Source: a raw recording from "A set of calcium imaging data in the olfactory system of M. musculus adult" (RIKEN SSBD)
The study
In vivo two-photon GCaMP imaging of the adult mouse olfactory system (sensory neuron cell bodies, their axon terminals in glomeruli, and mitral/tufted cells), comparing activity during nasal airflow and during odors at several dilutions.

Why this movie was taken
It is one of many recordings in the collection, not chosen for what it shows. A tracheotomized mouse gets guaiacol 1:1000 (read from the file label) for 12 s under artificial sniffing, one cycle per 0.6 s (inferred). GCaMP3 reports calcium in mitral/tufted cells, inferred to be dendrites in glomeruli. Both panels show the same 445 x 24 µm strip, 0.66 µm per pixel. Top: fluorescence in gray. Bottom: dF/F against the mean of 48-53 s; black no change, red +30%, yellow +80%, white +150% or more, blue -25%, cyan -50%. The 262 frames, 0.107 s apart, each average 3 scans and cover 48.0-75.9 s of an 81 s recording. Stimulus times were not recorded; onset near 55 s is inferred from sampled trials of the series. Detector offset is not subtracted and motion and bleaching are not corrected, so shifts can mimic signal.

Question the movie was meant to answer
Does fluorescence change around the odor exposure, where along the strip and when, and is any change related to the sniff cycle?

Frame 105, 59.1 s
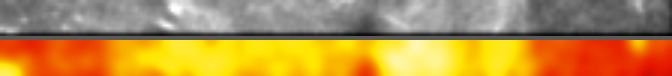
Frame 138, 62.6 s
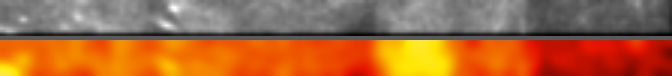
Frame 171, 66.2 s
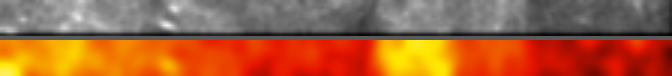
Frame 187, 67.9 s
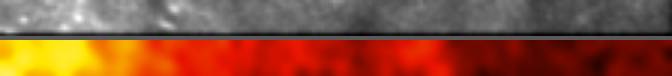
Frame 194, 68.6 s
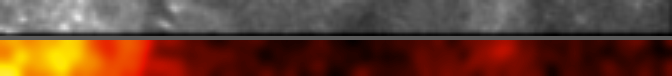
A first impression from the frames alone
Odor shifts the sniff phase of one territory, from in step to nearly opposite. Seen, from the note measurements: outer end and middle stretch peak together before odor. During odor the outer end peaks about 0.15-0.2 s later, and 0.2-0.3 s later near odor end. The 66.2 and 66.3 s frames show the opposition directly, with the middle rising as the outer end dims slightly. With a 0.6 s cycle, a 0.3 s lag is opposite phase. Inference: a fixed conduction delay would have been present before odor, so a different input or inhibition must dominate during odor. Later receptor activation at low effective concentration, or inhibition driven by the strongly active middle and patch, could do this. The second predicts that the outer-end dip follows the neighbors' peak. Slow indicator dynamics alone would also lag, but would hardly make the lag grow with time.

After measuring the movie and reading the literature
Odor delays one territory's pulse within each sniff
In a mouse smell centre, one patch of tissue pulses in step with its neighbours on clean air, lags them by about a quarter of a sniff when an odor arrives, and lags further during the 12-second exposure, in all four recordings opened, which are apparently repeats of one field with one odor.

The cause cannot be tested here: there is no inhibition block, receptor-axon signal, blank trial, other sniff rate or axial motion reference. What follows about timing is measured; what follows about mechanism is inferred.

Mitral and tufted dendrites in the bulb pulse with each sniff, even in clean air. In this strip the slow left end and the long middle stretch then pulse almost together, the outer end leading by 21-31 ms (4 of 4 trials), with a frame-difference correlation of 0.83-0.87.

Guaiacol breaks this in 4 of 4 trials. Early in odor the outer end lags by 142-155 ms, a quarter of a 0.60 s cycle; over the last six odor cycles it lags by 187-253 ms. Correlation with the middle turns negative in all four. Growth averages 78 ms and survives cycle shuffling, three detrending windows and three sub-regions. It is much smaller elsewhere, though the patch also slips by 10-18 ms in 4 of 4. Near-opposite timing, 257-307 ms, is reached only after the inferred odor end.

Processing is an unlikely cause. An in-step rhythm on the real slow trend gives no lag, and slow filtering stops near 93 ms. Frame averaging and gray coding apply alike to all regions. Spread light shortens lags, but its fading inflates growth: subtracting the right zone in full leaves 17-59 ms, pooled p=0.0005, with the FOV2_9 interval including zero. Lateral motion is under 0.1 um in the outer part.

The reader is right that a fixed conduction delay fails. Late excitation and inhibition remain open. I lean to an early drive, shared and adapting, plus a later lasting one. An imposed split agrees from first to last window in 4 of 4, but unevenly, and FOV2_9 has a late reversal. Inhibition from the patch is not needed, as it returns near its clean-air rhythm while the outer end stays late. Inhibition from the middle and strong strips is possible, since they keep pulsing strongly. The predicted dip after the neighbours' peak was not seen, in a weak test.

Odor shifting the airflow-locked phase is reportedly the source's own finding (paper not opened). The nearest paper opened shows glomerular input changing over successive inhalations (PMC8059884). What I did not find in print is lag growth within a constant odor, and it rests on four trials of what is apparently one field and one odor.

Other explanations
1. Phasic inhibition from active neighbours, about 25%; not excluded. For: lags beyond a quarter cycle; negative late correlation in 4 of 4; after odor the middle and strong strips still pulse at 0.187-0.209 and 0.253-0.275, above their pre-odor 0.108-0.136, while the outer end stays near opposite. Against: the patch is not needed, since it is back near its pre-odor airflow rhythm (0.047-0.055 against 0.040-0.045) while outer 257-307 ms lags persist. The reader's prediction that the outer dip follows the neighbours' peak was not met: trough near 0.45 s early and 0.55 s late after a middle peak near 0/0.6 s, though six coarse bins and calcium smoothing make this weak.
2. Slow indicator or dendritic calcium alone, about 5%: low-pass surrogates stop at about 93 ms lag with at most 14 ms growth. A slow filter plus a true delay is not excluded.
3. Spread light, about 5%. It pulls lags toward zero, so it does not make the lag, but it inflates growth. It could also make part of the pre-odor in-step signal: if spread were 0.45 of the middle, the pre-odor residue would be only 0.013-0.020. Against that, the right zone shows only 0.020-0.023 and the patch, lying between bright strips, 0.040-0.045, against 0.047-0.054 at the outer end.
4. Fixed odor-arrival or receptor delay, about 5%: first onset is only 60-90 ms after the middle (right zone 40-80 ms).
5. Motion, about 3%: lateral 0.03-0.09 um in the outer part during odor; axial motion could not be tested.
6. Detrending, averaging or display, about 2%: an in-step surrogate on the real slow trend gave -7 to -1 ms. Three-scan averaging (5.6 frames per cycle), 8-bit coding and smoothing apply equally to all regions and leave the fundamental unaliased.

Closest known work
Nearest opened: PMC8059884 (passages). Glomerular glutamate input changes over successive inhalations (adapting, facilitating, suppressive), with variable latency. Same: slow, glomerulus-specific change in inhalation-linked drive. Differs: amplitude over time, not sniff phase.
Nearest in effect: Iwata et al. 2017 (no PMC id, not opened; via PMC12506969, opened in passages): odors shift airflow-locked phase. Left as possibly new: growth of the lag within one constant exposure, seen in 4 of 4 trials of one field.
PMC4672005 (passages): timing and amplitude change from sniff 1 to 7 in a way correlated with dilution; dilution delays are a few ms (2.9 ms median), in awake mice, spikes.
PMC7378796 (passages): odor-evoked phase shift of putative mitral cells, described as an advance; here a delay.
PMC6597857 (passages): artificial inhalation, diverse latencies, inhalation-linked suppression rare; includes 0.25 Hz inhalation.
PMC12236928 (passages): mitral/tufted cells of late glomeruli mostly inhibited early in the response; bears on the inhibition rival.

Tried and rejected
Onset delay as the cause; low-pass and in-step surrogates; background scales 0-1.25, detrending windows and sub-regions, which did not remove the growth. Left-half registration gave false jumps of about 10 um and was not used for drift. Phases at 70-76 s were not interpreted: outer amplitude is often 0.01-0.05. An earlier draft called the patch silent after odor; that was wrong, it returns near its clean-air rhythm. FOV2_9 output in a check was cut off; its numbers come from checks.

